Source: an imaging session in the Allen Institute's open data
# A thin sheet of fast cells in a visual cortex that fast motion quiets

A high-contrast grating racing across the screen ought to be a powerful stimulus for primary visual cortex. In this mouse it mostly turned the cortex down: averaged over directions, strongly suppressed neurons outnumbered strongly excited ones by three or four to one. Half of the excited cells lay at just one of eight recorded depths, 212 µm below the surface. They responded within about 50 ms, and some kept time with stripes passing 15 times a second. Only 44 µm beneath them, activity fell to about a quarter of its level on a plain grey screen.

Stronger stimulation did not mean more activity elsewhere in the session either. Half of the cells driven by slow gratings preferred faint ones, and they answered a bold grating better when it came among faster ones. The column seems to signal the strength of a stimulus mainly by which cells it allows to fire.

## The circuit and the experiment

Primary visual cortex receives the eye's signals through the thalamus, whose axons end most densely in layer 4 and the bottom of layer 3. The same input recruits inhibitory neurons, so each cell's response is what remains of its excitation after inhibition. Depth matters because the layers differ in their inputs and send their output to different places.

The mouse, a seven-month-old female, carried the calcium indicator jGCaMP8s in excitatory and inhibitory neurons alike, tethered to ribosomes to concentrate it in cell bodies. A two-photon microscope followed 3,807 neurons in a column 400 µm wide, at eight depths from 44 to 336 µm, 9.5 times a second. Responses are given as percentage changes in fluorescence (ΔF/F).

Cell types and layers were not identified. Cell bodies were sparse at 44 µm, smallest at 212 and 256 µm, and larger again at 336 µm. My reading is that 212 µm lies near the border of layers 3 and 4, and that the deepest cells may already belong to layer 5.

The mouse watched without a task or reward. Gratings drifted in one of eight directions for two seconds, separated by one second of grey, with occasional blank trials. In contrast blocks they drifted at 1 Hz and ranged from 5% to 80% contrast. In speed blocks they stayed at 80% and drifted at 1 to 15 Hz, or 25 to 375 degrees per second. Stripe width never changed, so speed cannot be separated from flicker rate. The two kinds of 14-minute block alternated twice, with six minutes of grey in the middle.

The mouse sat almost still for eight minutes and then ran for most of the rest of the hour, at a remarkable median of about 85 cm/s by the wheel's reading. Everything below about fast gratings therefore describes a highly active animal.

## Fast motion excites one depth and suppresses the next

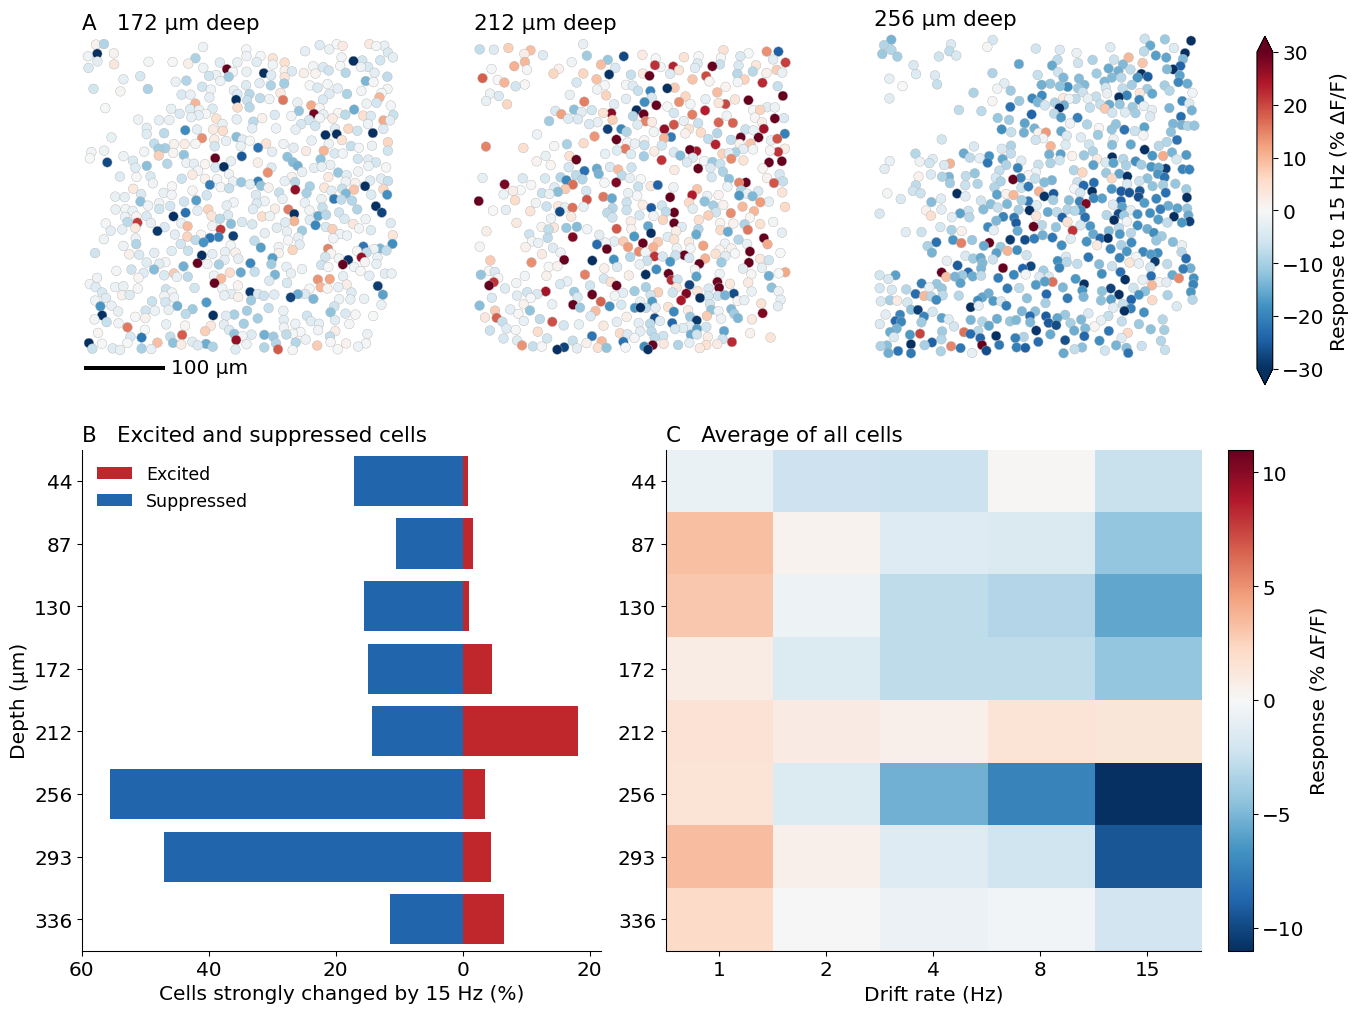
At 15 Hz, 24% of all cells were strongly suppressed and 5.6% strongly excited, where "strongly" means a reliable change of more than 10% ΔF/F from the preceding grey, averaged over all directions. At most one cell met this standard when imaginary trials were placed in the long grey period. Against that quieter period, the shares were 18% and 5.4%. About 15% of cells were excited by at least one direction, but total inferred firing still fell by about 40%.

The excited cells made up 18% of the neurons at 212 µm, against 4.6% at the depth just above and 3.5% just below (panels A and B). These 104 neurons, which I will call fast cells, were spread over all four quarters of the field. They formed a sheet, apparently less than about 85 µm thick. A weaker second tier lay at 336 µm, where a quarter of the cells were excited but only 6.6% strongly.

Directly below the sheet, 55% of cells at 256 µm and 47% at 293 µm were strongly suppressed, compared with 11–17% at every other depth. Suppression deepened steadily with speed (panel C). The average cell at 256 µm brightened by 1.5% at 1 Hz, dimmed by 5% at 4 Hz and dimmed by 11% at 15 Hz. Its inferred firing fell to 27% of the rate during the long grey period.

Suppression was not confined to the deep cells, however. Inferred firing at 130 µm also fell to 27%. The cells under the sheet stand out largely because they were twice as active on grey and had more to lose.

The pattern was very dependable. The fast cells rose and the 256 µm population fell on all 108 presentations, including the 12 on which the mouse was slow or stopped. Individual cells responded nearly identically in the two speed blocks, half an hour apart (correlation 0.94). Nor did the dimming come from the surrounding mesh of axons and dendrites: 77% of cells at 256 µm dimmed reliably more than their surroundings.

Other work shows that the visual thalamus responds much more strongly to high temporal frequencies in alert animals (Reinhold, Resulaj and Scanziani, 2023). A likely explanation is that fast input recruits inhibition across the column, and only cells with strong, fast excitation of their own rise above it. Fast gratings might instead withdraw a steady excitatory input. Calcium signals cannot tell these two apart.

## The fast cells behave like direct targets of the thalamus

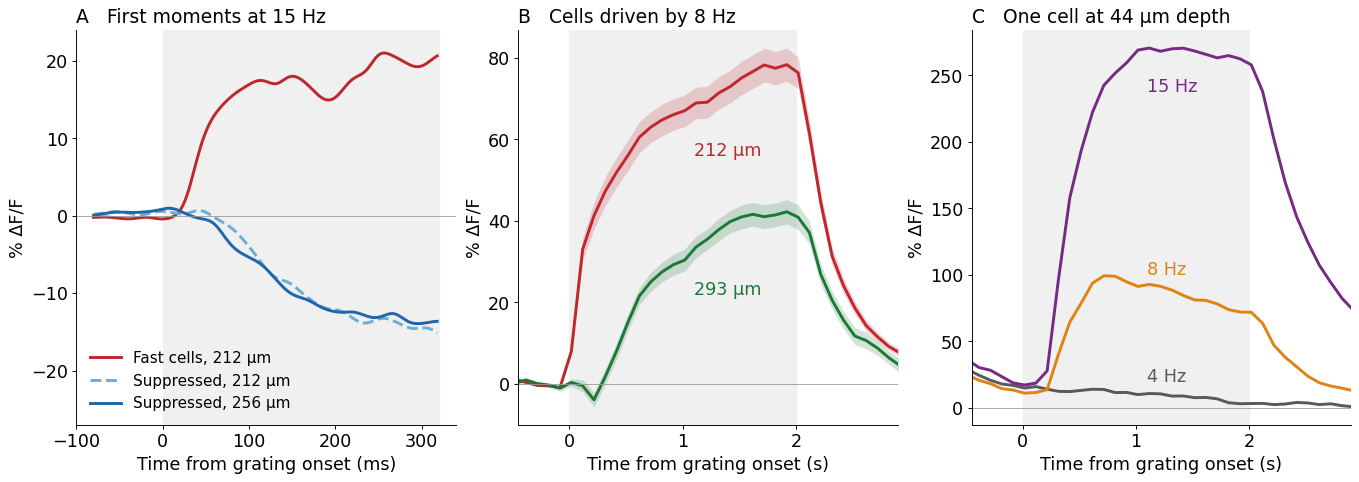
The fast cells reached half of their initial response about 45 ms after the grating appeared (panel A). Suppressed cells reached half of their initial fall at 110–145 ms, depending on depth. The absolute times are uncertain by a few tens of milliseconds, and calcium falls more slowly than it rises, so the gap overstates any delay in inhibition.

Of the 104 fast cells, 60 rose and fell in step with individual stripes at 8 Hz, and 26 still did so at 15 Hz. This is faster than the imaging rate, but it is detectable because each stripe arrives at a known time. None locked to control frequencies that were absent from the screen. Of the 43 cells in the whole column that followed 15 Hz, 30 lay at 212 µm.

These cells were sharply tuned for orientation. At 15 Hz they gave 109% ΔF/F to their best direction, 70% to the opposite direction and nothing to the perpendicular ones, measured on trials not used to choose the direction. Horizontal stripes were favoured by 44% of them, where an even spread would give 25%. About three quarters of the fast cells also responded at 1 Hz, where the group's best-direction response was a third as large.

Early responses, stripe-by-stripe locking and sharp orientation tuning are the marks of excitatory simple cells fed directly by the thalamus. That identity is an inference, but it fits better than fast-spiking interneurons, which in mice are usually broadly tuned.

Nothing here shows that the sheet itself shuts down the cells beneath it. Horizontal stripes drove the sheet about twice as hard as vertical ones, yet suppression was almost equal for all directions. Nor did a larger rise in the sheet on a given trial bring a deeper fall below it (correlation near zero). The two groups may be parallel results of the same input, although a floor on suppression could hide a link.

## Some cells break through after a delay

Slow gratings produced responses that were prompt and nearly flat. Across well-driven cells, the response in the first 0.6 s was 95% of that in the last half second. Faster gratings produced responses that grew: the same ratio was 68% at 4 Hz and 54% at 8 Hz.

The extreme case lay at 293 µm, where 90 cells responded well to 8 Hz (panel B above). At 0.2 s, when their counterparts at 212 µm had already reached half of their peak, this deep group had not begun to rise, and 69% were slightly below baseline. They took 0.6 s to reach half of their peak, as did cells at 130 µm, and went on climbing for another second. At 15 Hz the deep group averaged 1% ΔF/F against 32% at 8 Hz: only about a fifth still broke through, and a third were suppressed.

Calcium accumulation can make steady firing look like a ramp, and probably contributes at all depths. It cannot explain the late start, nor why cells at the same depth responded promptly at 1 Hz. My guess is that these neurons receive excitation together with inhibition that weakens during the stimulus. At 8 Hz the excitation wins after a few hundred milliseconds, and at 15 Hz it usually does not. A brief flash of fast motion would then engage a different set of cells from a sustained one.

## Contrast changes which cells fire

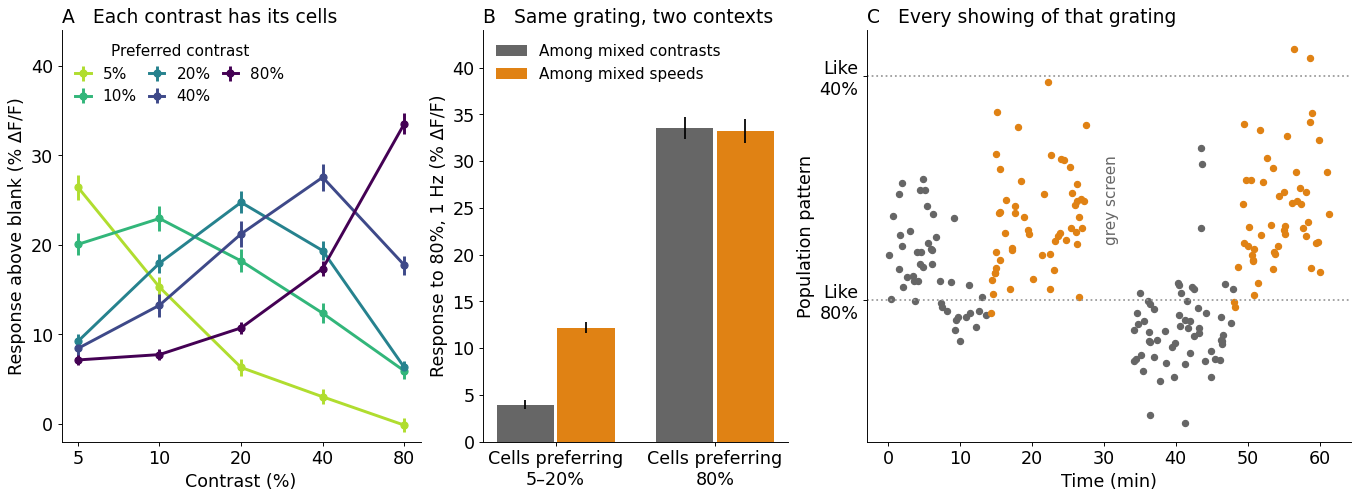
Slow gratings clearly drove 2,465 cells, 65% of the column. Only 31% of these responded best at the highest contrast. The rest divided almost evenly among the other four levels, with 18% preferring 5% contrast, the faintest shown (panel A, drawn from trials not used to assign preferences). On average, that faint-preferring group gave 27% ΔF/F at 5% contrast and nothing at 80%.

In all, 1,270 cells preferred 20% contrast or less. On independent trials 89% of them again responded more to their preferred contrast than to 80%, and 46% did so significantly as single cells. The preference held both at rest and during running, and in uncorrected fluorescence.

As a result, a sixteenfold rise in contrast did not increase the column's average activity. It slipped from 7.0% to 5.2% ΔF/F, never far from the 6.4% of blank trials. The faintest grating was nonetheless well represented: its direction could be read from the population on 92% of single trials, where chance is 12.5%.

Millman and colleagues (2020) found that VIP interneurons favour low contrast and somatostatin interneurons high contrast. They proposed that the VIP cells release pyramidal cells from inhibition when input is weak. That mechanism could produce these curves. In their data, however, low-contrast preference was commonest in layer 2/3. Here it was at least as common deeper down, reaching 62% of driven cells at 256 µm, against 46–54% at 87–172 µm. It was rarest, at 39%, at the depth of the fast sheet.

Among cells preferring low contrast, 35% were strongly suppressed by 15 Hz, against 11% of those preferring the highest contrast. But the former were twice as active on grey, and among equally active cells the gap shrank to 29% against 20%, so evidence for a shared brake is weak.

## Recent experience brings cells back

One stimulus, the 1 Hz grating at 80% contrast, appeared in both kinds of block. In contrast blocks it was the strongest thing on the screen. In speed blocks it was surrounded by equally bold, faster gratings.

In that second setting, cells that preferred low contrast tripled their response, from 4% to 12% ΔF/F (panel B), and 80% of them changed in that direction. Measured against the moment just before each grating, the response still more than doubled. Cells that preferred high contrast gave about 33% in both settings, although on running trials alone they were about 6% weaker in speed blocks. The population's pattern shifted toward the one normally evoked by a fainter grating, as though 80% contrast had become roughly 65% (panel C).

The effect came and went with the blocks, so it was not drift. On fast-running trials alone, the low-contrast cells gave 15%, then 4%, then 10% across the last three blocks. The shift built up over about the first minute of a speed block, although few trials constrain that estimate. The boost was nearly twice as large straight after a 15 Hz grating as after a 1 Hz one. Stillness early in the session pushed the pattern the same way, so an unmeasured change in arousal could contribute.

Mouse visual cortex is known to adapt to a high-contrast environment as if all contrasts had been scaled down (Tring and colleagues, 2024). For a cell that dislikes high contrast, such scaling is a release, though it should have weakened the high-contrast cells more than it did. Recovery from fatigue also fits. The low-contrast cells were only about half as active overall in speed blocks, and the more a cell had been quieted, the more its response grew (correlation 0.55). The session cannot separate these explanations.

Change over the hour was modest by comparison. Preferred responses fell by about 16% between the two speed blocks, while well-driven cells kept their tuning (median correlation 0.89). Fading of the fluorescence by 2–7% may account for some of that fall.

## At rest, the whole column beats at 4 Hz

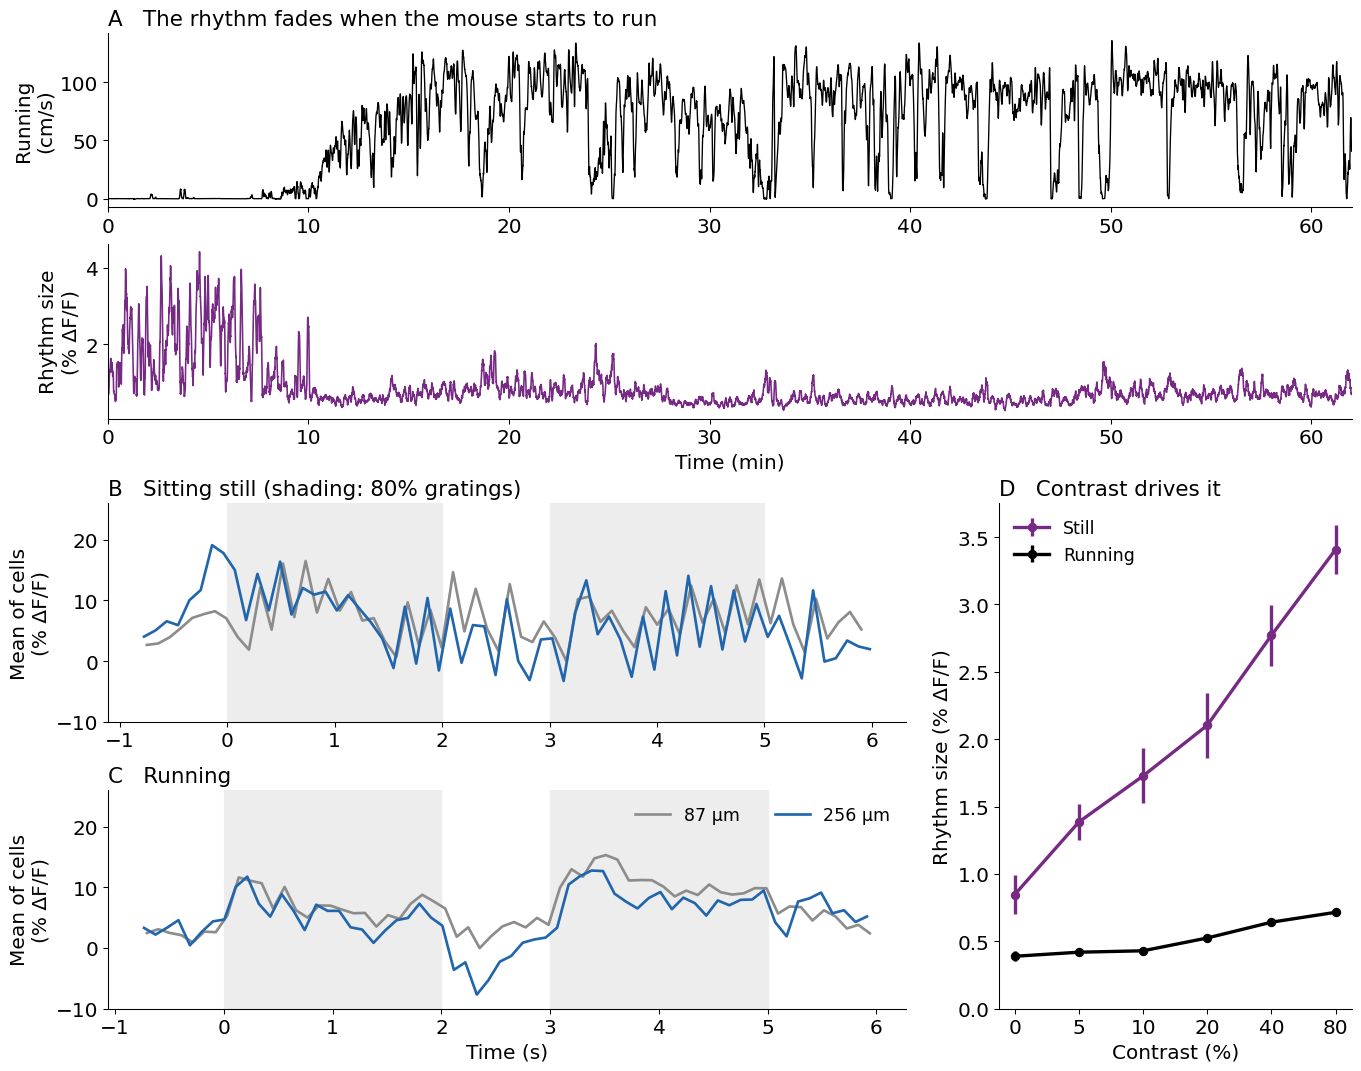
During the first eight minutes, the column repeatedly broke into a rhythm peaking at 4.0 Hz, although the gratings then drifted at only 1 Hz. Power between 3 and 6 Hz was about 19 times that during running with the same gratings. A level reached during just 1% of that running time was exceeded for 43% of this still period (panels A to C).

The rhythm involved every depth. It was detectable in 79% of individual cells, and in more than 90% at 256 and 293 µm, although light from neighbouring cells may inflate those figures. Vision drove it: its size grew steadily from 0.9% ΔF/F on blank trials to 3.4% at the highest contrast (panel D), and it was largest just after a strong grating ended. Brain movement is an unlikely source, because virtually all cells brightened together and the rhythm faded as the animal began to move.

Stillness and early time in the session are largely confounded here. The rhythm did return during later pauses, but more weakly, passing the same level 16% of the time. It resembles the visually evoked 3–5 Hz oscillation that reduces cortical responsiveness in awake mice (Einstein and colleagues, 2017), which has been tied to the loop between thalamus and cortex (Nestvogel and McCormick, 2022).

Once the mouse ran, cells' responses to their preferred gratings were about 45% larger, yet the column's average activity during gratings hardly changed. The direction of a 5% grating could be read on 98% of running trials, against 83% at rest. Running seems to have replaced a shared beat with more selective firing.

The gratings also affected the running. Slow, bold gratings sped the mouse up by about 10 cm/s, and 14 blank trials within the speed blocks slowed it by about 25 cm/s. Fast gratings changed its pace by only about 3 cm/s or less, so braking does not explain their suppression of the cortex.

## A lone cell near the surface favours fast motion

The largest direction-averaged response to 15 Hz in the entire column came from outside the sheet. It belonged to a single neuron at 44 µm, in or at the edge of layer 1, and it was the only strongly excited cell among the 111 at that depth (panel C of the second figure).

In speed blocks this neuron was not excited at 4 Hz or slower. It gave 67% ΔF/F at 8 Hz and 223% at 15 Hz, twice as much as any other cell. It responded to all eight directions and on 106 of 108 trials, while the tissue around it barely changed. Unlike the fast cells, it waited about a quarter of a second before starting. Yet in contrast blocks, slow horizontal stripes set off bursts above 100% ΔF/F on 20 of 42 resting trials, against none of 73 running trials.

Two other cells at that depth were also particular. One responded at 4 and 8 Hz but not 15 Hz. The other reached 104% ΔF/F at 20% contrast and only 7% at 80%.

Layer 1 neurons are inhibitory, so the fast-motion cell may be an interneuron that damps nearby dendrites when the scene moves very quickly. It starts too late to cause the initial suppression, though it could help to sustain it. One cell is an anecdote, but it suggests that even a sharp speed preference can depend on the animal's state.

## What remains open

These results come from one column in one unusually energetic mouse, with no record of pupil size or eye position available. They show that fast motion excited a narrow band of cells while suppressing much of the tissue above and below, and that many neurons responded only within a limited range of contrast, which shifted with recent experience. That inhibition sets these limits is the simplest common explanation, but it was not measured. The most useful next facts would be the molecular identity of the fast cells, and whether their sheet still stands out in a mouse that sits still.

